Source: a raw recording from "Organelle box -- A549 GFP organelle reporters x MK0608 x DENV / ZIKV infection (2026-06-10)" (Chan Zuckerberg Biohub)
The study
Live A549 human lung adenocarcinoma cells carrying one GFP organelle marker and one mCherry virus reporter were filmed with or without dengue or Zika virus, and with MK-0608, an inhibitor of viral genome replication, or its solvent DMSO. The collection allows these conditions to be compared.

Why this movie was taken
It is one of 15 fields of the dengue plus MK-0608 (30 uM) condition with this marker; nobody chose it for what it shows. Top left: GFP-G3BP1, a stress granule marker. Top right: label-free phase, one plane. Bottom left: mCherry reporter pAL40, a dengue infection sensor; from general knowledge, such sensors are anchored in the endoplasmic reticulum and move into the nucleus once cut by the viral protease. Bottom right: merge, GFP green, mCherry magenta. Four spinning-disk frames at 0, 6, 12 and 18 h after the first; filming began a few hours after virus was added, dose not given. 0.352 µm per pixel. GFP is a maximum projection that may not span the whole cell depth; display gamma 0.7, and the brightest parts can saturate. No bleaching, drift or focus correction. Cells can move, divide or detach unseen between frames.

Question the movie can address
In cells given dengue virus and MK-0608, how are G3BP1 and the sensor distributed, and does either change over 18 h?

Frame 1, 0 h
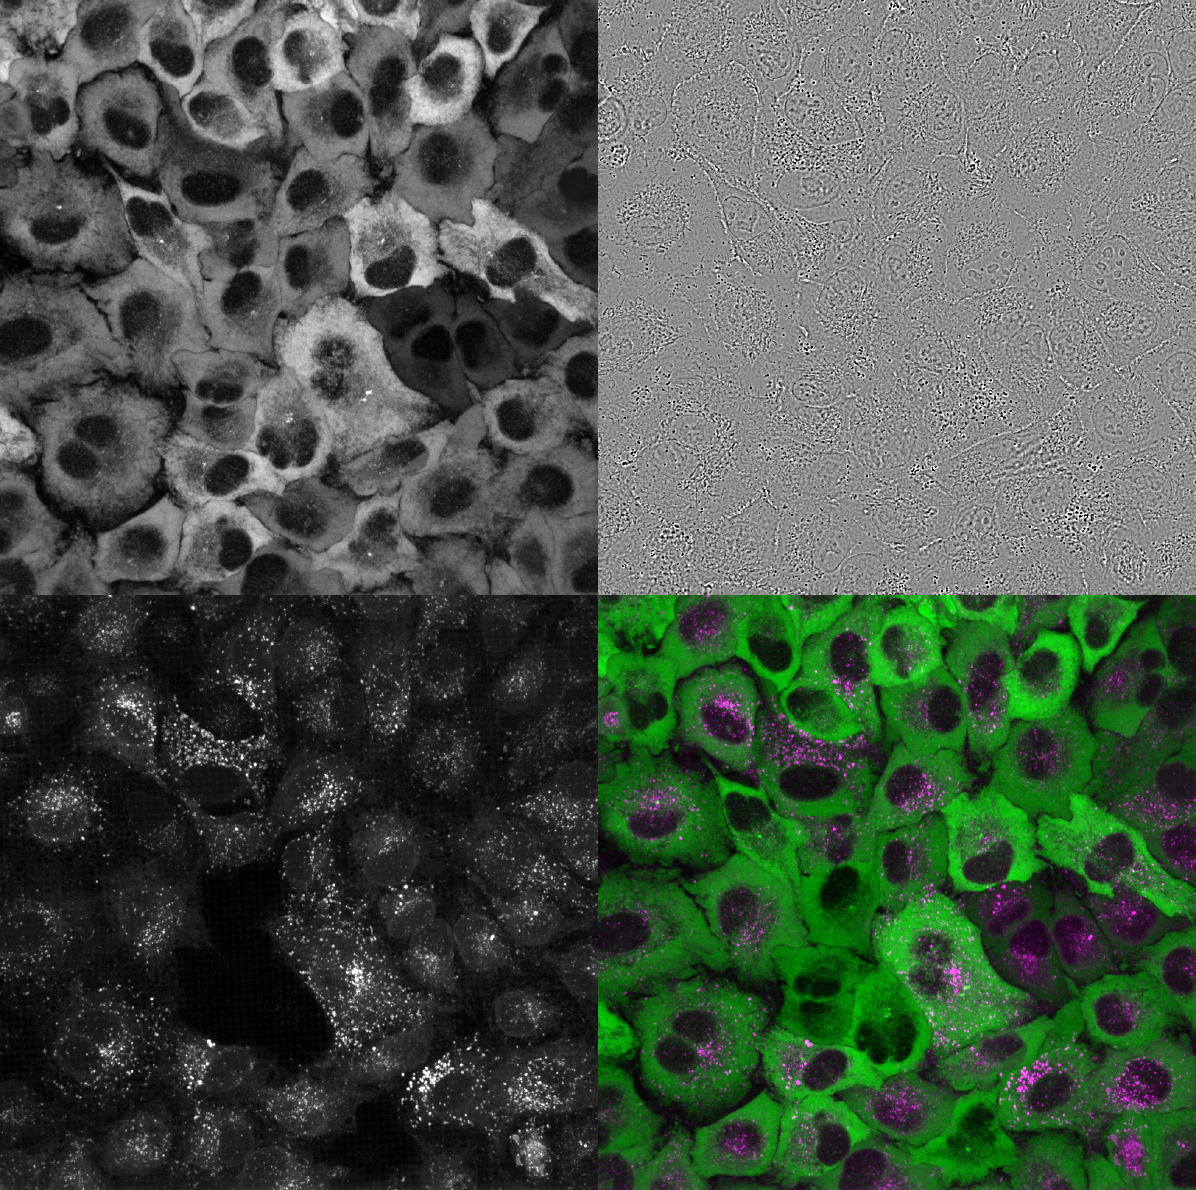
G3BP1 is an RNA-binding protein that normally stays dispersed in the cytoplasm. When translation initiation stalls, for instance after double-stranded RNA activates PKR, it condenses with untranslated mRNA into stress granules. Dengue virus translates its polyprotein at the endoplasmic reticulum, where the viral NS2B-NS3 protease should cut the sensor and send mCherry into the nucleus. MK-0608, a nucleoside analogue, blocks the viral polymerase, so incoming genomes could still be translated but should not be amplified. The experiment asks whether protease activity or a stress response emerges despite that block.

At this first time point the A549 cells form a nearly confluent, well-spread layer and look largely unstressed. G3BP1 fills the cytoplasm smoothly and is low in nuclei; its level differs widely between neighbours, probably reflecting reporter expression. A few cells carry one or several bright G3BP1 specks, some beside the nucleus; uninfected fields show similar specks, so they are probably baseline. The sensor's brightest signal is in cytoplasmic puncta, often clustered near the nucleus, some of which may be lysosomes holding acid-resistant mCherry. A much fainter cytoplasmic haze with nuclear rims fits the uncut, ER-anchored pool. Several cells have almost no sensor and cannot report infection. Faint signal over some nuclei is no stronger than in uninfected fields, so this frame cannot say which cells the virus has entered.

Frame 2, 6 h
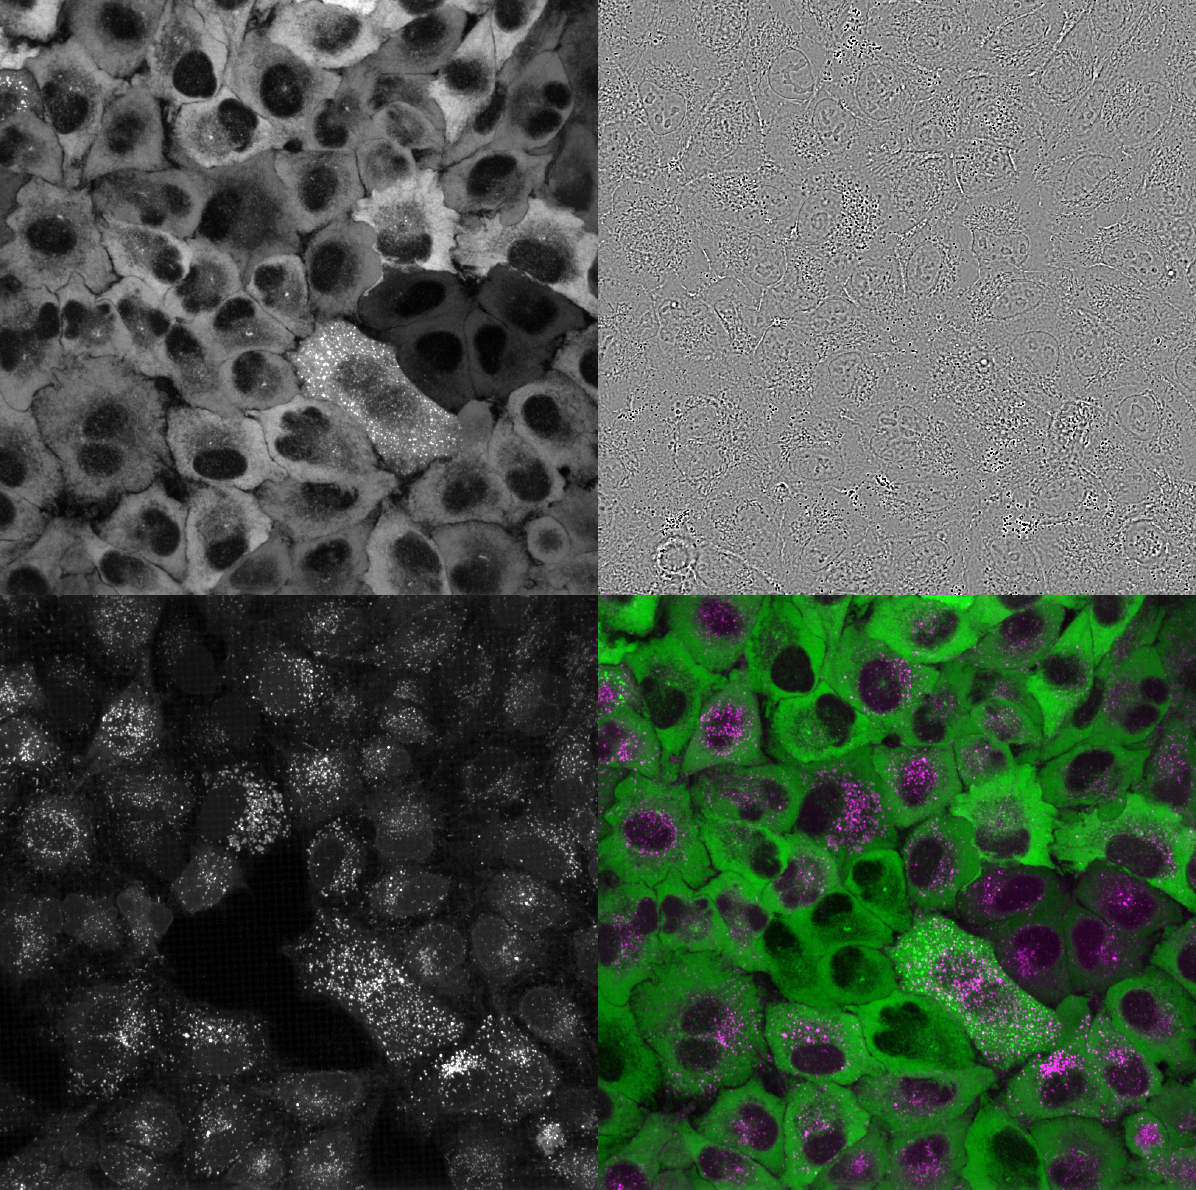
One cell has mounted a stress granule-like response while its neighbours have not. The large, strongly G3BP1-expressing cell, which held only a few specks at 0 h, now has G3BP1 condensed into many small foci, typically about 0.7 µm across, throughout its cytoplasm. A cell at the field's edge also shows bright foci, but most cells keep G3BP1 diffuse. This cell may have stalled translation, by PKR sensing viral RNA or by an unrelated stress. None of three uninfected fields, with or without MK-0608, held such a cell at this time, but the event is too rare for that to settle the cause. High G3BP1 also lowers the threshold for condensation, although another bright cell nearby stays largely smooth, so abundance alone is probably not enough.

The sensor gives no sign that dengue protease is the trigger: in the granule-bearing cell it remains punctate, without clear nuclear filling, and its puncta meet G3BP1 foci no more often than chance. The faint nuclear sensor in the G3BP1-poor cluster next to it has not clearly risen. Across the layer the sensor still looks as it does in uninfected cells, whereas a dengue field given only DMSO already has many filled nuclei by now. Protease activity is therefore low or late under MK-0608, though this frame cannot tell which cells are infected.

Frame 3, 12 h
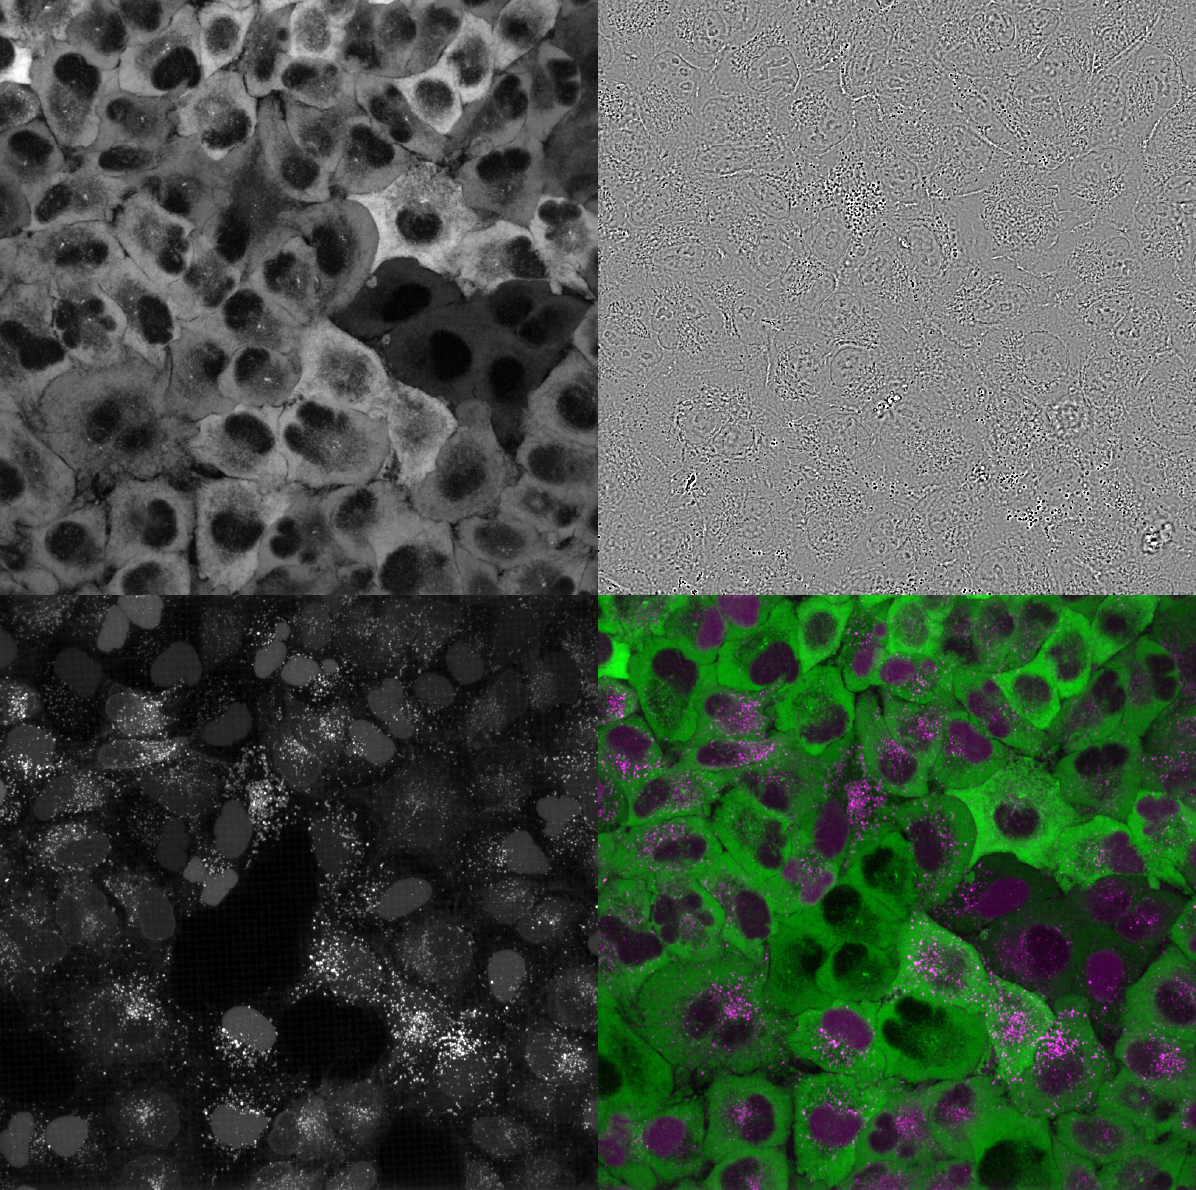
Dengue protease now appears active in many cells despite MK-0608. The sensor, almost entirely cytoplasmic at 6 h, smoothly fills numerous nuclei across the layer, including at least two in the G3BP1-poor cluster; about a third of nuclei are now clearly brighter than the cytoplasm around them, while others keep dark nuclei and puncta. The absence of a sensor response at 6 h therefore did not mean those cells were uninfected. Uninfected fields, with or without MK-0608, show no such filling, so neither the drug nor time in culture explains it. A similar ER-anchored reporter moved to the nucleus from about 8 h after dengue infection but not in mock cells (PMC9640912). Under DMSO a dengue field reached a comparable fraction by 6 h, so MK-0608 seems to delay release rather than prevent it. Protease translated from incoming genomes may have accumulated slowly, or inhibition of replication may be incomplete.

This release is not accompanied by visible stress granules: G3BP1 stays diffuse in the cells with filled nuclei. The earlier granule-like response has also reversed. Two bright, smooth cells now occupy the granule-bearing cell's place, probably its daughters after an unseen division, since it seemed to contain two nuclei at 6 h. Their foci have dissolved, consistent with a transient stress. Neither shows clear nuclear sensor, so that episode came and went without detectable protease activity, though sensing of viral RNA would not need any.

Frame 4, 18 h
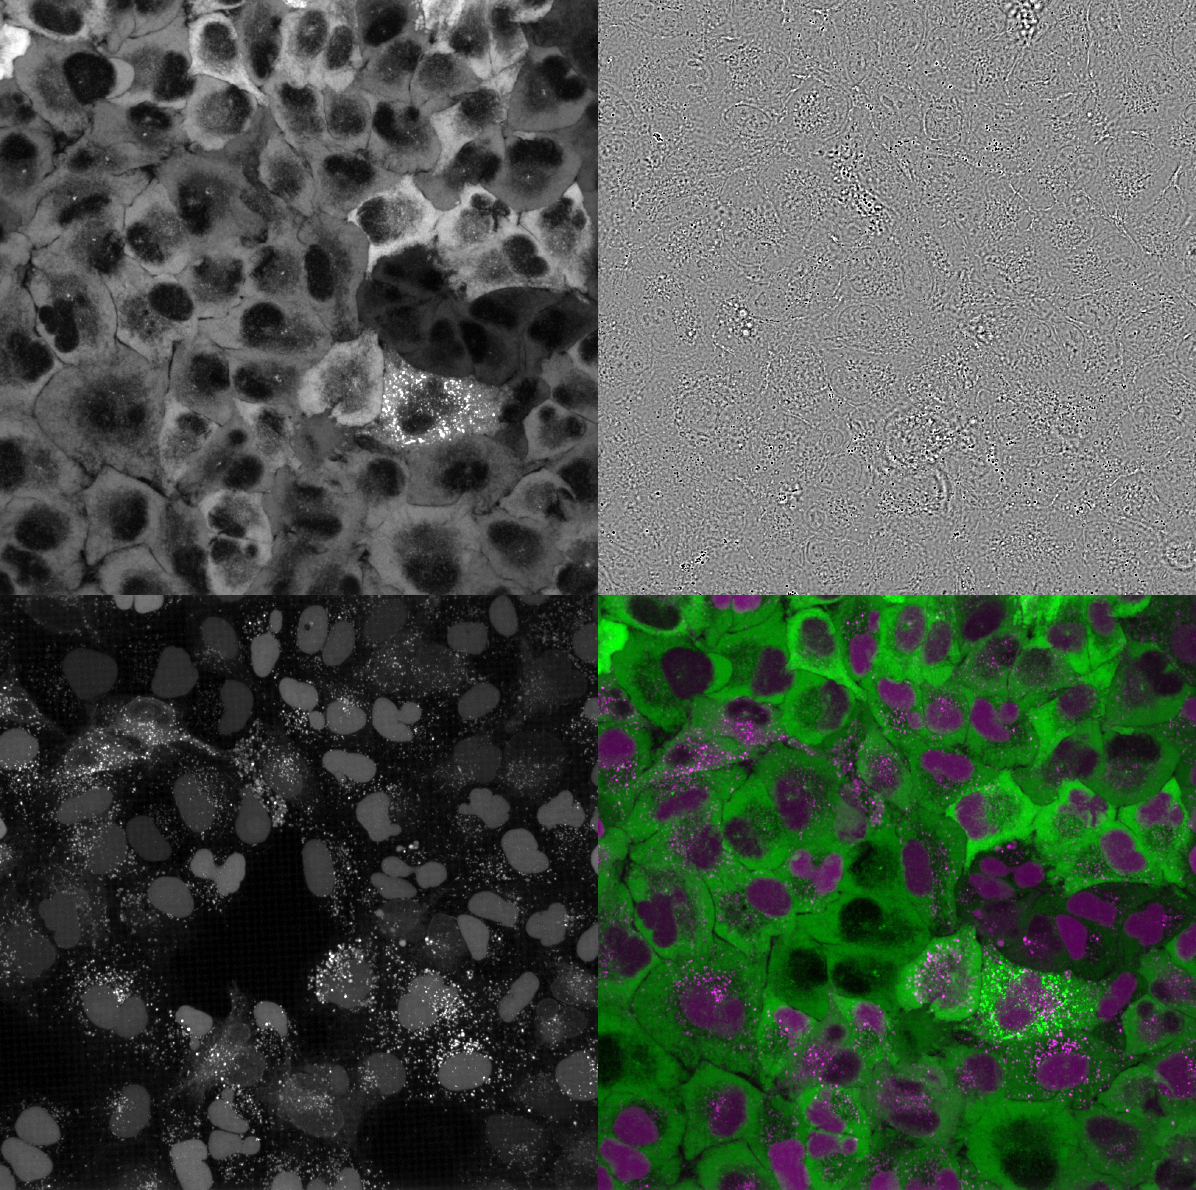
Sensor release has spread through most of the layer. Filled nuclei are more numerous and generally brighter than at 12 h, and now include most of the G3BP1-poor cluster. The faint cytoplasmic sensor around nuclei has fallen by about a third since 6 h, as expected if the ER-anchored pool is being cut; in uninfected fields it does not fall and nuclei stay unfilled. Cleavage is irreversible, so nuclear mCherry can accumulate even if protease stays scarce; the rise does not by itself show that dengue has escaped MK-0608. The drug still has an effect: in a dengue field with DMSO, nuclei are about twice as bright at this time. Cells lacking the sensor keep dark nuclei, so the signal comes from the sensor. The layer remains confluent, without widespread cell loss.

Stress granule-like condensation has returned in one cell, probably one of the two presumed daughters, whose cytoplasm is packed with bright G3BP1 foci, coarser than those at 6 h. Its presumed sister stays smooth. Both now have nuclear sensor, so release can occur with or without granules, even between probable sisters, and most other cells with filled nuclei also keep G3BP1 diffuse. Recurrence suggests this lineage condenses easily, perhaps because G3BP1 is abundant, but a separate trigger seems needed. Viral RNA sensing is a candidate: the DMSO dengue field has roughly ten granule-bearing cells at this time and the uninfected fields have none. In hepatitis C virus-infected cells given interferon, stress granules also form and dissolve repeatedly (PMC4996823).

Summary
Dengue translates its polyprotein at the endoplasmic reticulum, where its protease should cut the sensor and send mCherry into the nucleus. MK-0608 should block genome amplification but not translation of incoming genomes. G3BP1 condenses into stress granules when translation initiation stalls.

At 0 h and 6 h, the sensor was mainly in cytoplasmic puncta over a faint ER-like haze, as in uninfected cells. By 12 h it filled about a third of nuclei, and by 18 h those of most sensor-expressing cells, generally more brightly, while the cytoplasmic haze dimmed. Uninfected fields, with or without MK-0608, never showed this, so it fits growing dengue protease activity. A dengue field with DMSO reached the 12 h state by 6 h and ended with nuclei about twice as bright, so MK-0608 seems to delay and weaken release without preventing it.

G3BP1 stayed diffuse in most cells throughout. One strongly expressing cell filled with small foci at 6 h; two smooth cells, probably its daughters, occupied its place at 12 h, and one of these probably condensed G3BP1 again by 18 h. A cell at the field's edge also had foci at 6 h. The layer remained confluent without widespread loss, so sensor release did not bring general stress granule formation or death.

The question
The movie answers the descriptive question clearly, and control fields narrow the cause. The sensor changes: it is punctate and cytoplasmic at 0 and 6 h, then increasingly nuclear at 12 and 18 h. G3BP1 remains diffuse and cytoplasmic in most cells, with rare granule-like episodes at 6 and 18 h. Most cells with nuclear sensor lack visible granules, but six-hour sampling could miss brief ones. Cells without sensor keep dark nuclei at 18 h, so the nuclear signal comes from the sensor, and its absence in uninfected fields makes virus-independent release unlikely. A second field of the same well behaves the same way. What remains open is whether the protease came from incoming genomes alone or from incompletely blocked replication. The comparison rests on a few fields, with one dengue-plus-DMSO field; viral RNA measurements and replicate wells would be needed to size the drug effect.

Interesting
1. Granule-like foci recur in what is probably one lineage, and at 18 h are coarser than at 6 h (median about 0.9 against 0.7 µm, with many larger clumps). High G3BP1 may prime these cells for repeated stress. At 18 h the DMSO dengue field has roughly ten granule-bearing cells, each MK-0608 dengue field about one, and the uninfected fields none, so viral RNA may be the trigger and the drug may limit it. The condensation is clear; the lineage and cause are uncertain. Imaging every few minutes, with eIF3 or poly(A) RNA staining and PKR knockout, would test this.

2. Many nuclei are lobed or fragmented, including some at 0 h. Uninfected cells with DMSO or MK-0608 also have such nuclei, so neither infection nor drug is required; crowding or division errors in this line could explain them. Filled nuclei show their outlines more sharply, which may make lobing look commoner late in the movie. A DNA or lamin marker in all conditions would show whether infection adds to it.

3. The G3BP1-poor cluster seems to grow from about four nuclei at 6 h to about seven at 18 h, most with nuclear sensor. Cells may divide despite protease activity, or cleaved mCherry may enter nuclei during division. Some of the small bodies may be lobes of one nucleus, and cells can migrate, so this is tentative. Tracking division against sensor entry, with a protease-resistant sensor, would test it.

